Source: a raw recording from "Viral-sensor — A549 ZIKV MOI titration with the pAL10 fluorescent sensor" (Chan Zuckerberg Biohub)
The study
Live human A549 lung adenocarcinoma cells carrying a fluorescent Zika-virus sensor were filmed on a Dragonfly confocal, in an uninfected well and in wells given Zika virus at MOI 0.2, 1 or 5 (16 fields each). It is part of a viral-sensor timelapse effort.

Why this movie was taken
It is one field of the MOI 5 well (04), not chosen for what it shows. Left: pAL10 sensor fluorescence (white), a projection that may not span the full cell depth, reduced in size, gamma 0.7, fixed contrast; the brightest parts can saturate. Right: label-free phase of the same field, one plane. From general knowledge, not the record, such sensors are anchored in the endoplasmic reticulum and move into the nucleus once the viral protease cuts them. There is no separate nuclear or viral marker. 100 frames, 30 min apart, 0 to 49.5 h after the first frame; time since infection is not recorded. 0.412 µm per pixel. Bleaching, drift and focus are uncorrected. Fields of a well can overlap.

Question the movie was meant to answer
Do the sensor's brightness and location, and the cells' appearance, change over time at MOI 5, and if so when and in which cells?

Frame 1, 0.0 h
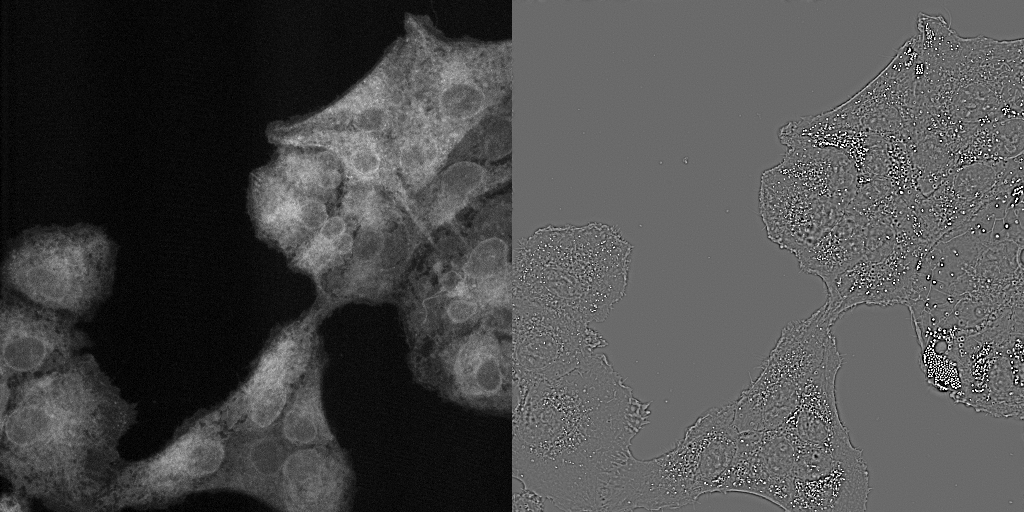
These A549 cells, an epithelial line from a lung adenocarcinoma, carry pAL10 as a reporter of Zika protease activity. Zika remodels the endoplasmic reticulum (ER) to copy its RNA, and its NS2B-NS3 protease, held on ER membranes, cuts the viral polyprotein there. Sensors of this type are generally tethered to the same membranes, so the protease can also cut them and free a fluorescent fragment that enters the nucleus. The experiment asks whether, when and in which cells that shift happens after a high dose; at MOI 5 nearly every cell should meet virus, though not all need become productively infected together.

At present the sensor looks uncut in essentially all cells. It fills the cytoplasm as a fine mesh, thickest around the nucleus, and traces many nuclear envelopes as bright rims, as expected for ER continuous with the outer nuclear membrane, while nuclear interiors stay dimmer. Cells differ in brightness, probably from unequal expression and thickness. They are spread and attached in islands, one pair joined by a narrow cell bridge, with ruffled free edges. Phase shows refractile granules, probably lipid droplets or vesicles, densest in a few cells that also have dark sensor-free holes. This could be stress or ordinary variation, and does not establish infection.

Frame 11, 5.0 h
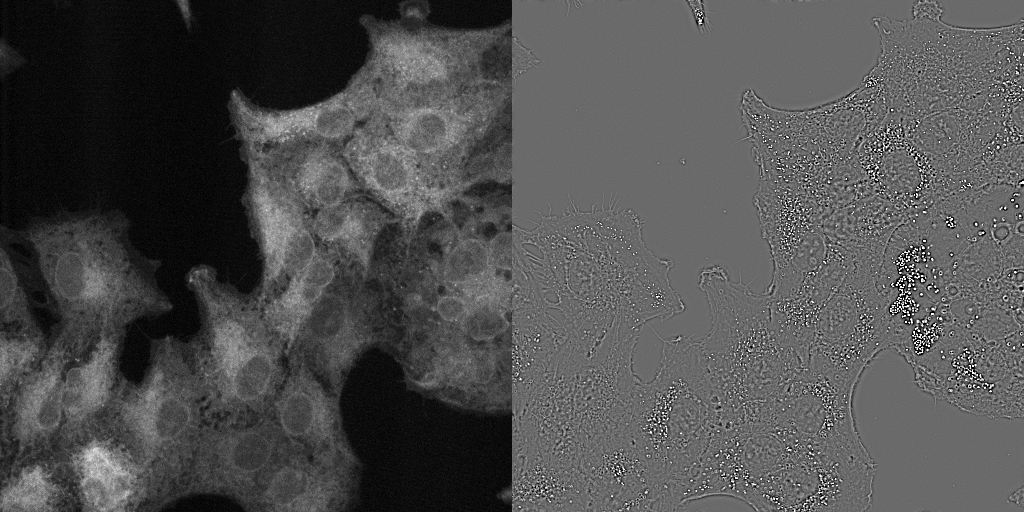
The A549 cells are still migrating and dividing, and no cell yet shows convincing sensor release. Nuclear interiors stay dimmer than the surrounding ER and most keep a bright envelope rim, so protease activity is either absent or too low to move the reporter. In Zika infection generally, viral protein must build up before cleavage shows.

Cells at the free edges push out and withdraw protrusions, and the narrow bridge broadens as neighbours move in, joining the islands. One cell in the lower-left group pulls in by 4.0 h, leaving retraction fibres on the substrate and a central sensor-poor zone, probably chromosomes that exclude ER. By 5.0 h two adjacent cells with separate nuclei lie there, fitting a completed mitosis. The bright cells below it could be thicker or simply express more sensor.

In the granule-rich island, refractile bodies gather into a dense cluster and sensor-free holes become more prominent nearby. These could be lipid droplets or vacuoles; they were present at the start and do not identify infection.

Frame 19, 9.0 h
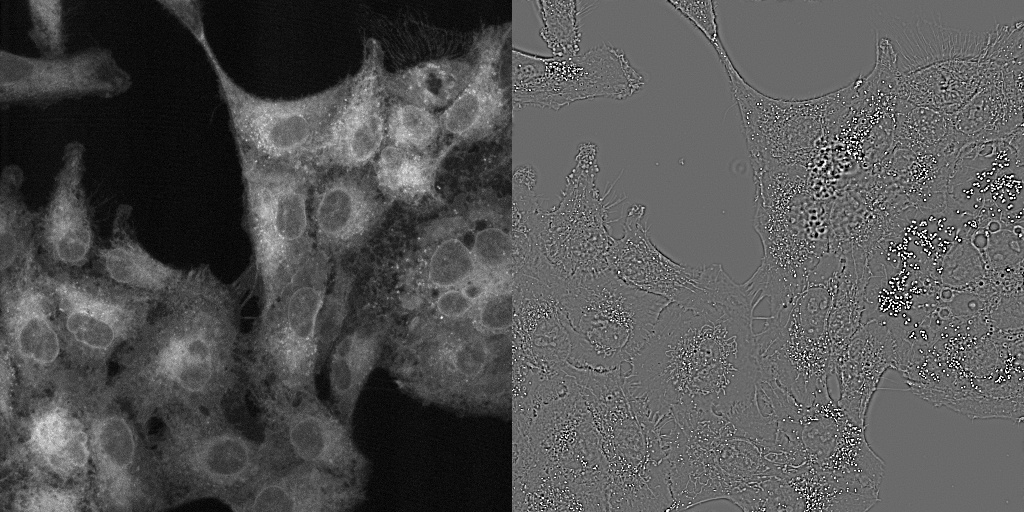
The cells remain proliferative and motile, with no convincing sign of protease release, but one cell dies. Within the upper island, a cell squeezed between neighbours shows an even, rimless bright patch from 7.0 to 8.0 h; by 8.5 h it breaks into bright blebs among refractile bubbles, and at 9.0 h only a refractile cluster remains. This fits apoptosis. The patch could be an early-filled nucleus or simply piled-up cytoplasm, and occasional A549 death without visible sensor release occurs in other work (PMC5850402), so infection cannot be blamed.

Division continues. In the upper island one cell has divided by about 6.5 h, leaving two compact, bright daughters. A neighbour at 7.0 h is rounded, with a sensor-free centre where condensed chromosomes probably exclude ER, and is two cells by 7.5 h. A third has the same dark centre at 9.0 h, as does a small cell beside the granule-rich region at 8.0 h. At the lower-left free edge, another loses its nuclear rim by 7.5 h and is two small daughters among retraction fibres by 8.5 h.

These daughters rebuild rim-bounded nuclei dimmer than the surrounding ER, so mitosis alone has not left obvious sensor inside. A migrating cell attaches to the upper island through a long, tense process. In the granule-rich region, refractile bodies spread into an arc around several nuclei that may share one cytoplasm.

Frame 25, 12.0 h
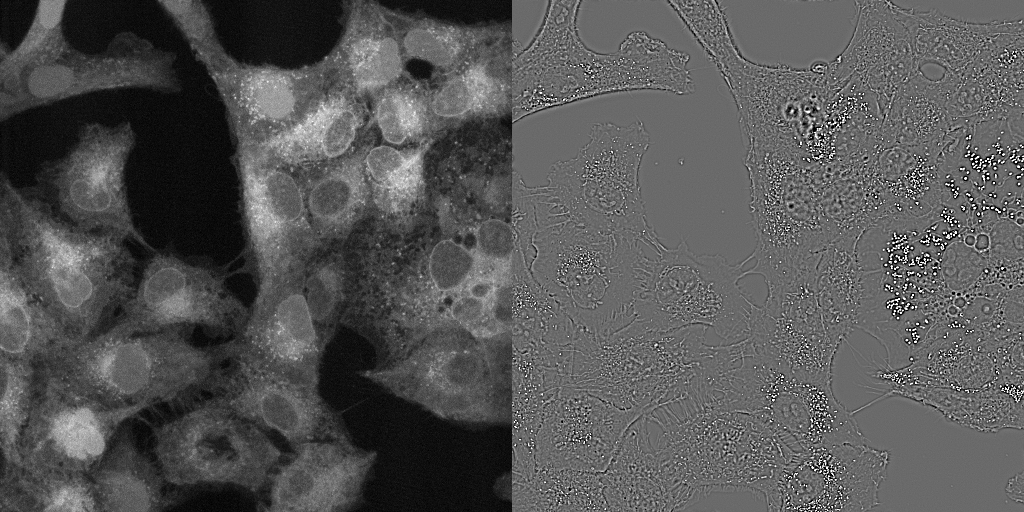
The sensor is now leaving the ER for the nucleus in a subset of cells, the first convincing sign of Zika protease activity here. In the left-hand cell of the upper island, the nucleus begins dimmer than the perinuclear ER with a visible rim, matches it by about 10.5 h, and by 12.0 h is a bright, filled oval. A flat cell apart from that island fills its nucleus from about 11.0 h without rounding, so thickness alone is a poor explanation. The bright lower-left cell shows a filled, lobed nucleus by 11.0 h, and several others follow by 12.0 h.

Gradual filling over one to two hours fits steadily accumulating cut fragment. Neighbours, including the granule-rich multinucleate region, still have rimmed, dimmer nuclei, so cells cross this threshold at different times, perhaps because entry or replication differs.

Division continues: a lower cell at 12.0 h has an irregular sensor-poor centre, probably mitotic chromosomes. Around the upper island's earlier mitotic cell, separate nuclei now border a gap that opened and is narrowing.

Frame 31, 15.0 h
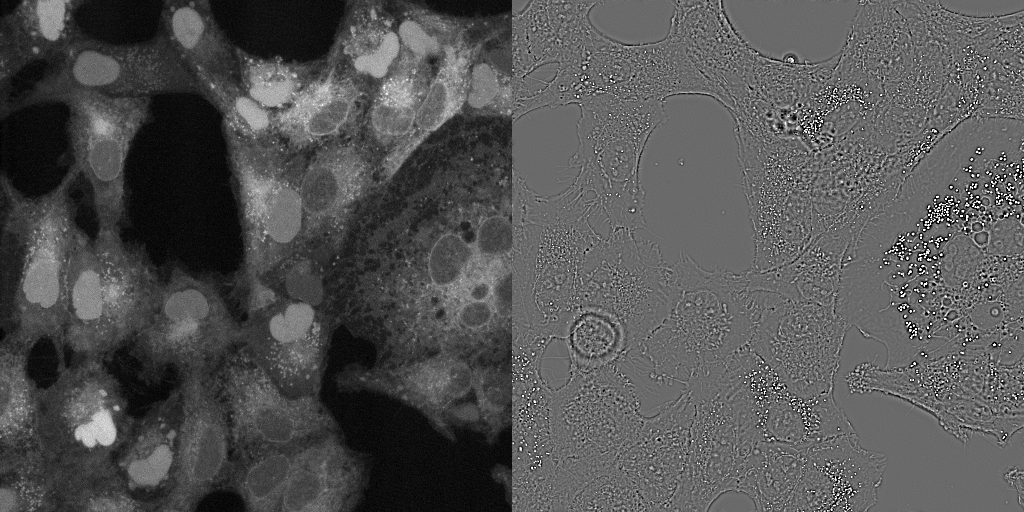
Zika protease activity now seems to have crossed the reporter's threshold in most cells of the field, though not all. In the left-hand group, nuclei that were still rimmed at 12.0 h fill over one to two hours, with several bright and rimless by 14.0 h. The lobed lower-left nucleus brightens further and looks like a cluster of separate lobes. Other nuclei turn kidney-shaped or bilobed, some curving around a bright juxtanuclear patch. In other work Zika packs ER into a large compartment beside the nucleus and bends the nucleus into a bean shape (PMC8699624), probably the cause here; early death is possible in the most lobed cell.

Sensor release does not immediately block mitotic entry. One cell with a partly filled nucleus has a sensor-poor centre among retraction fibres by 13.5 h and is still round at 15.0 h. The upper island's left-hand positive cell loses its filled nucleus by 13.0 h, replaced by a sensor-poor centre, pulls back along retraction fibres at 13.5 h, and is succeeded by two filled nuclei at 14.5 h, so it has probably divided. The lower mitotic cell divides by 12.5 h, and rimmed, dimmer nuclei occupy its area afterwards. The granule-rich multinucleate region also remains uncut.

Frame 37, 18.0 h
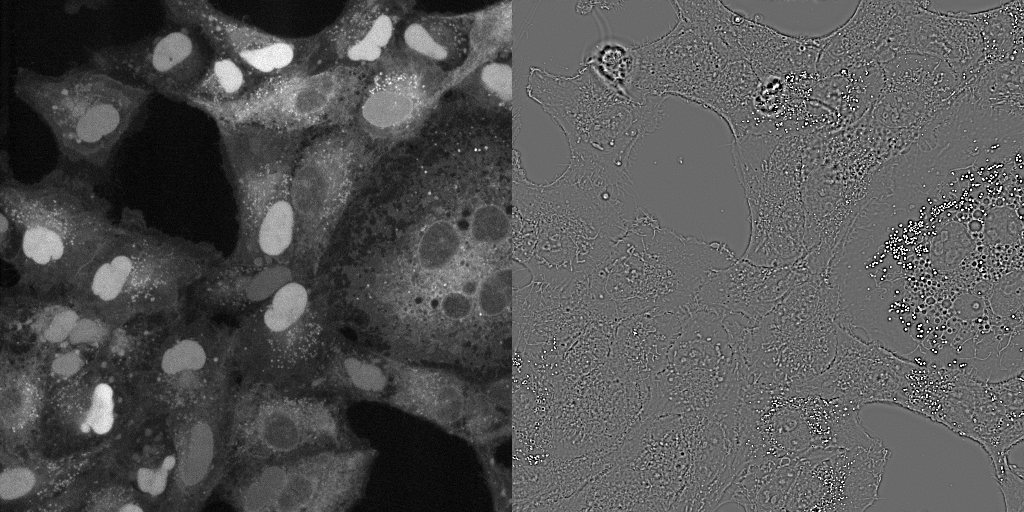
Protease release is spreading to late cells, and one reporter-positive cell has now died. The flat cell on the upper-left margin, whose nucleus was already filled at 15.0 h, retracts and blebs violently by 15.5 h. It is a granular, dim remnant by 16.0 h and a small refractile body afterwards. This speed and blebbing suggest apoptosis with membrane failure, plausibly virus-induced, though one death cannot prove the cause.

The spread cell beneath it loses its nuclear rim as its nucleus fills between 15.5 and 17.0 h, while it keeps ruffling. Cells in the upper and lower-right groups follow, and earlier positive nuclei brighten against fading ER, consistent with continuing cleavage. A few cells, including the granule-rich multinucleate one, still have rimmed, dim nuclei.

The round lower-left cell respreads by 16.5 h, and three small, unequal nuclear bodies refill there by about 17.5 h, two of them side by side. This looks like a faulty, perhaps multipolar, mitosis; Zika-infected neural progenitors make such divisions more often than uninfected ones (PMC5180086), but one case cannot show the virus caused it. The nearby lobed nucleus becomes more compact without collapse, weakening the earlier suggestion of death.

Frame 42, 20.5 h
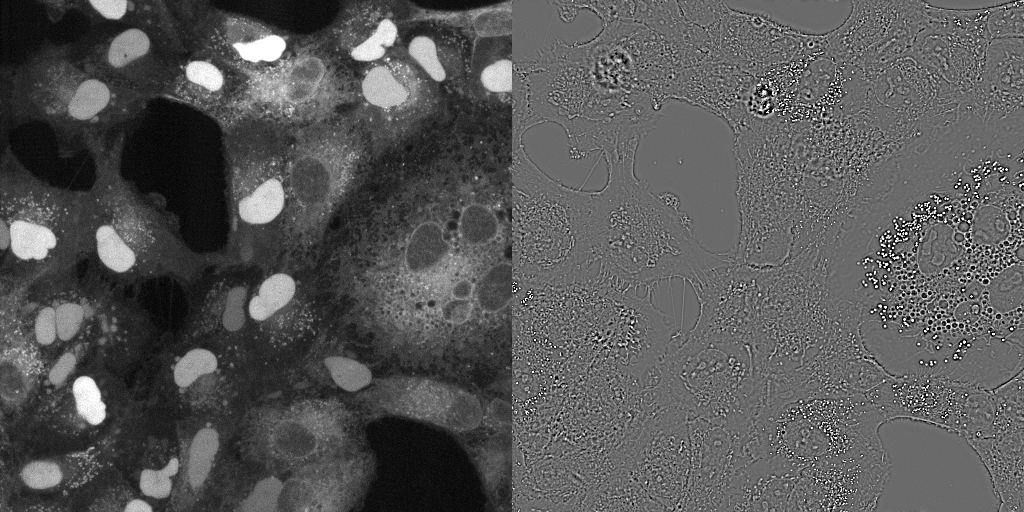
Most cells remain reporter-positive and alive, and cleavage continues to move sensor from the ER into nuclei. In the upper island, the cell that still had bright perinuclear ER at 18.0 h now has a brighter nucleus against dimmer cytoplasm. The narrow nucleus beside the lower-right gap also brightens. Many positive cells keep bright puncta beside the nucleus, perhaps residual ER-bound sensor or lysosomal material.

Protease activity has not stopped migration. A positive cell in the left-hand group ruffles into the gap from 18.5 h and reaches the upper-left cell by about 19.5 h, forming a cytoplasmic bridge. Openings and retraction fibres appear behind it as its trailing contacts withdraw, so this is more likely directed movement than cell collapse.

The granule-rich multinucleate cell and several others keep dim, rimmed nuclei, so they remain below the cleavage threshold or are uninfected. The multinucleate cell's largest sensor-free holes shrink or leave the plane, without sensor release. No new death is evident.

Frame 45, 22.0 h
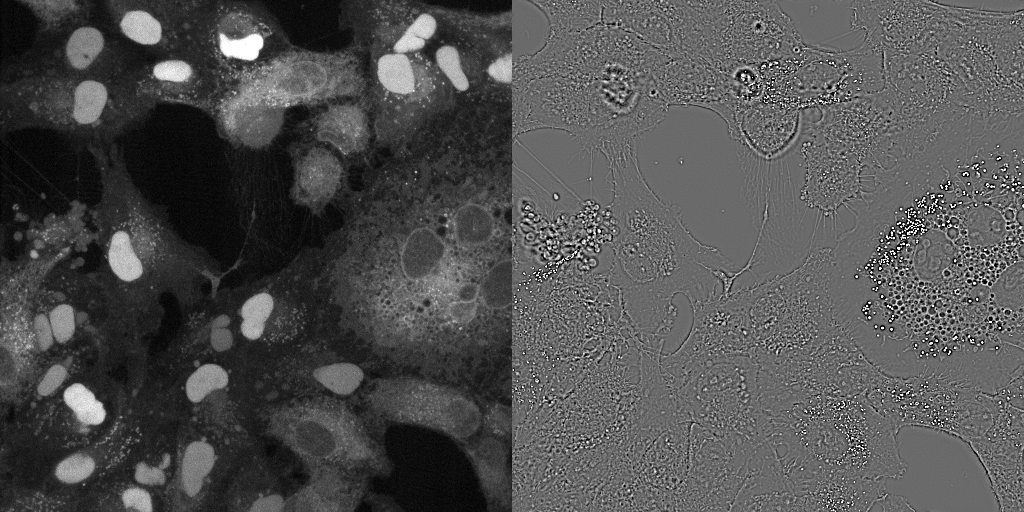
Two neighbouring cells enter mitosis while a second reporter-positive cell dies. The positive cell bordering the large gap has a sharply filled nucleus at 20.5 h; by 21.0 h that nucleus dims as its cytoplasm brightens. By 21.5 h sensor is almost even through a tapering cell, which rounds against the upper island by 22.0 h, trailing retraction fibres. Nuclear envelope breakdown probably lets the cut fragment mix into the cytoplasm, so the lost nuclear signal is not reversed cleavage. This supports sensor release being compatible with mitotic entry, though division is not yet visible. Its neighbour, still rimmed and dim at 21.0 h, becomes two compact bodies by 22.0 h, probably daughters.

At the left margin, the cell with a bright, lobed nucleus remains spread through 21.5 h, then is a cluster of blebs with its nuclear signal gone by 22.0 h. Abrupt blebbing suggests apoptosis with loss of nuclear and membrane integrity, again plausibly virus-induced. The multinucleate cell remains uncut.

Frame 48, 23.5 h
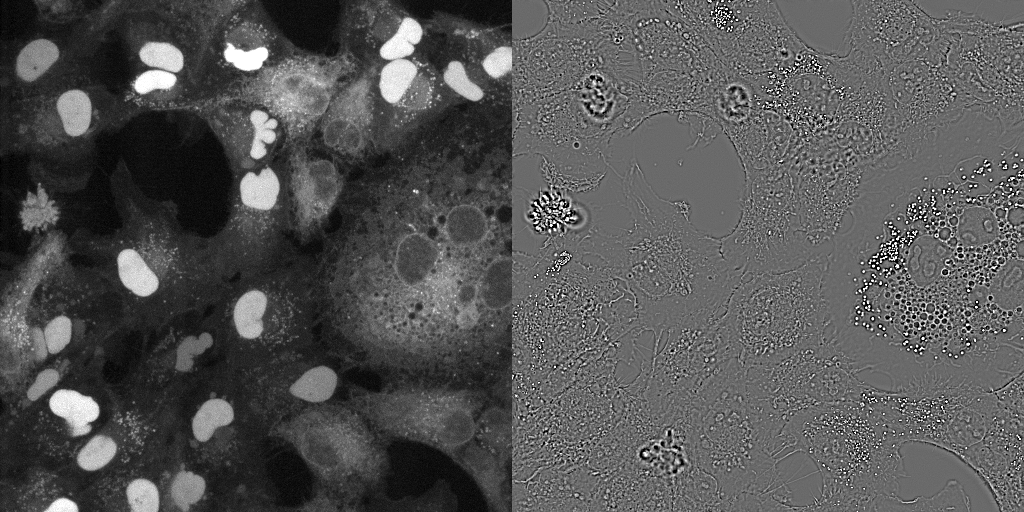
The reporter-positive cell that rounded up beside the gap has completed mitosis, confirming that sensor release need not stop division. Its lower daughter stretches along the old retraction fibres by 22.5 h with a faint nucleus. That nucleus is bright by 23.0 h, and the upper daughter's follows by 23.5 h. Each daughter has probably rebuilt its envelope and reimported inherited cut fragment, much faster than the first filling by new cleavage. The upper nucleus is finger-lobed and the lower one notched, perhaps from uneven envelope reassembly or infected cytoplasm pressing on them. The neighbouring daughters instead spread with rimmed, dim nuclei, so they remain uncut.

A third positive cell dies: near the bottom, one with a small lobed nucleus becomes refractile blebs and loses its sensor signal by 22.5 h. The left-margin corpse contracts into a compact, blebbed cluster. The left-hand migrating cell loses its upper bridge, then ruffles into the gap, which the spreading daughter also narrows. The multinucleate cell stays uncut.

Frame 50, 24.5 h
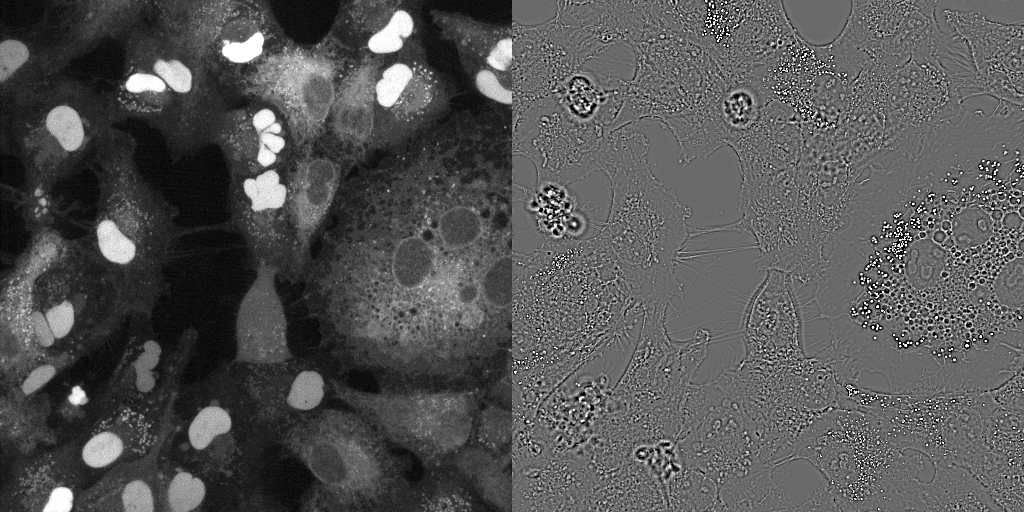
A fourth reporter-positive cell dies while another probably enters mitosis. In the lower-left cell with the very bright, lobed nucleus, the nucleus shrinks by 24.0 h and is a compact, bright body by 24.5 h, as the cell becomes coarsely blebbed. This fits apoptotic nuclear condensation, with some sensor still trapped in the remnant. The left-margin corpse instead loses nearly all its sensor while its refractile blebs persist, probably because its membranes now leak.

Below the recent daughters, a spread positive cell loses its kidney-shaped nuclear signal by 24.0 h as its cytoplasm brightens evenly, then pulls into a tapered body by 24.5 h. The smooth outline and lack of blebs match the earlier mitotic entry and favour nuclear envelope breakdown over death, though division is not yet visible. Its retraction helps reopen the gap, leaving thin strands between the migrating cell and the lower daughter. That daughter's nucleus becomes many-lobed as it enlarges its indentations. The multinucleate cell stays uncut.

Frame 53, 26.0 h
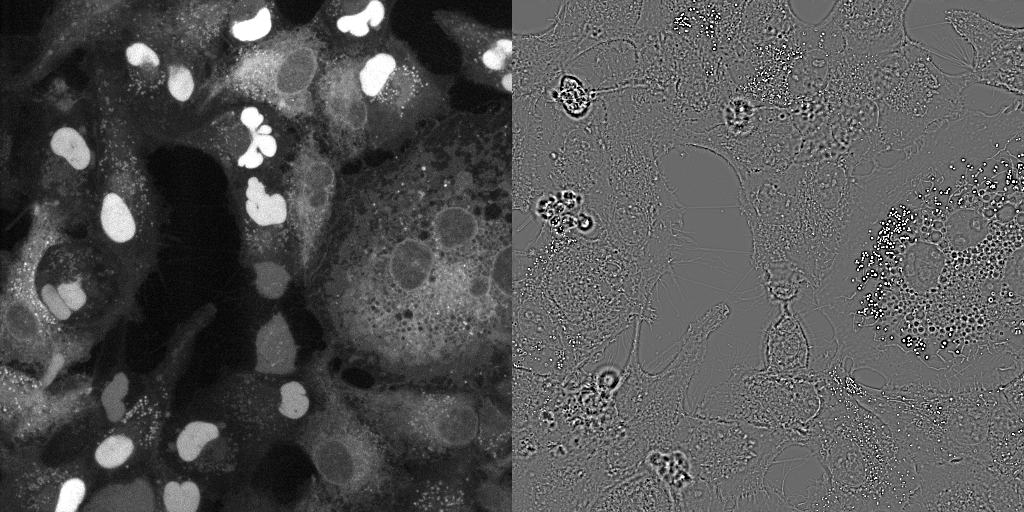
The reporter-positive cell below the recent daughters divides, a second case of sensor release preceding a completed division. It stays tapered and evenly filled through 25.5 h, then by 26.0 h is two bodies joined by a thin neck, probably late cytokinesis. The cut fragment is still diffuse in both, so nuclear import has not visibly resumed. Near the bottom edge, another positive cell loses its filled nucleus by 25.0 h as its cytoplasm brightens evenly, and remains so at 26.0 h. Without blebbing, this is probably another mitotic entry.

The lower-left dying cell loses its condensed bright remnant by 25.0 h while refractile blebs persist, consistent with its membranes now leaking too.

The upper daughter's nuclear lobes splay around a punctate juxtanuclear zone well after its envelope re-formed, favouring continuing cytoplasmic force over reassembly error alone. The left-hand migrating cell loses its strands across the gap and extends toward the upper island, reaching it by about 25.0 h. The multinucleate cell stays uncut.

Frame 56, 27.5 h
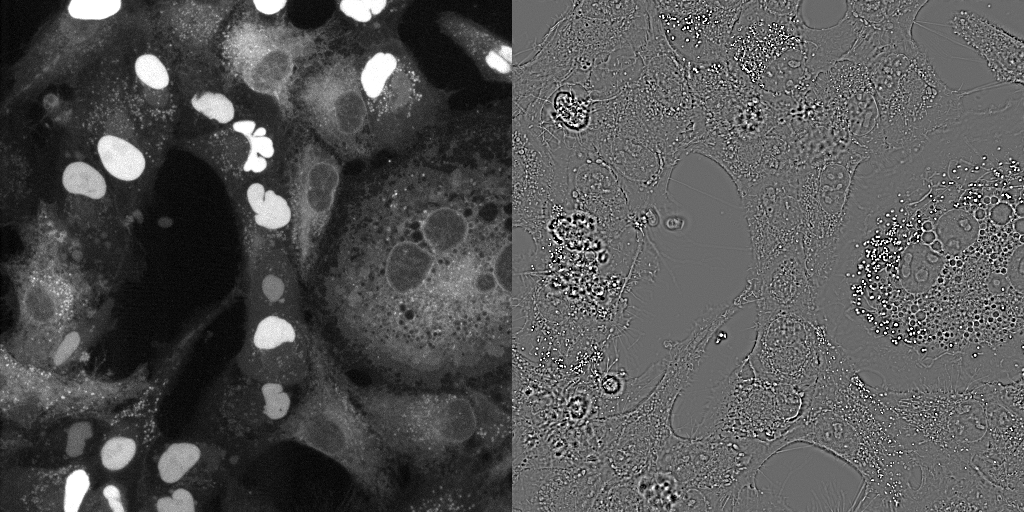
A fifth reporter-positive cell dies, while the newest daughters of a positive cell rebuild their nuclei unequally. In the left-hand group, the cell with two adjoining filled nuclei, a product of the earlier faulty mitosis, loses nearly all its nuclear signal by 26.5 h. Its cytoplasm had already cleared into a rounded, sensor-poor area beside the nuclei; it then becomes dim fragments separated by sensor-free spaces, with refractile blebs. This fits apoptosis with rapid membrane failure, plausibly from infection, the abnormal division or both. The granular, uncut neighbour spreads toward the vacated space by 27.5 h.

The lower daughter concentrates sensor in its nucleus by 26.5 h, as expected if its new envelope reimports inherited fragment. The upper daughter stays diffuse until a small, dim nucleus with tiny satellite bodies appears by 27.0 h, and it remains weak at 27.5 h. Unequal chromosome segregation or a leaky envelope could explain this.

At the bottom edge, a narrow filled nucleus appears where the cell had lost its nuclear signal, supporting mitotic exit. A protrusion from below crosses the gap to the daughters. The multinucleate cell stays uncut, though its largest holes become prominent again.

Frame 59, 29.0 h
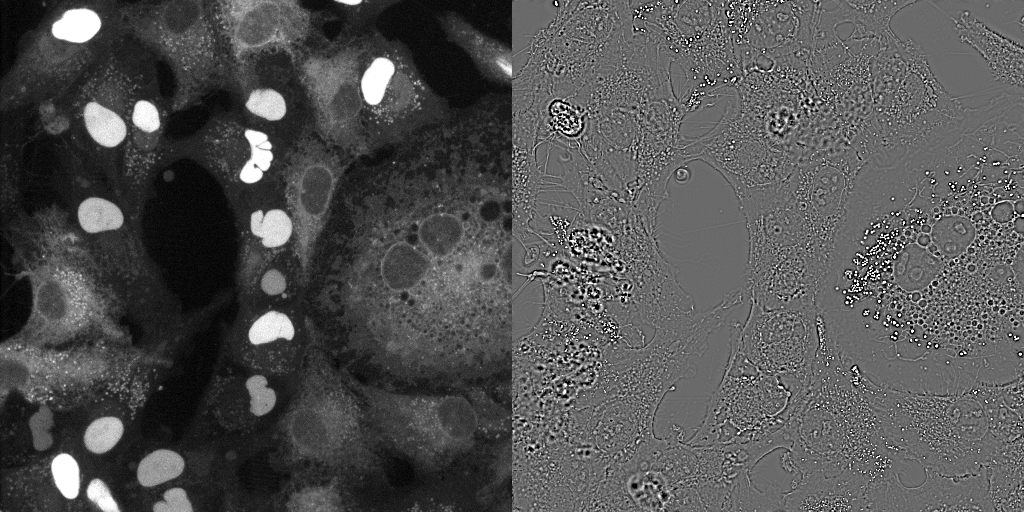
The reporter-positive cells mostly stay alive and motile, and they are closing the gap between the islands. A thin sheet from the left-hand group advances from 28.0 h and meets the protrusion from below by 29.0 h, leaving the upper part of the gap a separate oval. Contacts also part in the upper island, where a new opening leaves the finger-lobed cell attached by a bridge.

Several filled nuclei travel with a faint, round juxtanuclear zone ringed by puncta, and some flatten or bend beside it. In other work Zika gathers ER and replication sites into such a compartment on one side of the nucleus, including in A549 cells (PMC8699624, PMC13288479), so replication sites probably press on these nuclei.

The weak daughter nucleus stays dim with its satellite at 29.0 h, and its profile covers only about 80 square micrometres against 190 in its sister. This fits unequal segregation better than slow import alone, though a leaky envelope remains possible. In the left-hand group, the narrow filled nucleus left by the faulty mitosis vanishes by 28.5 h as refractile bodies spread nearby; this is probably another death, although the spreading neighbour could hide it.  The multinucleate cell stays uncut.

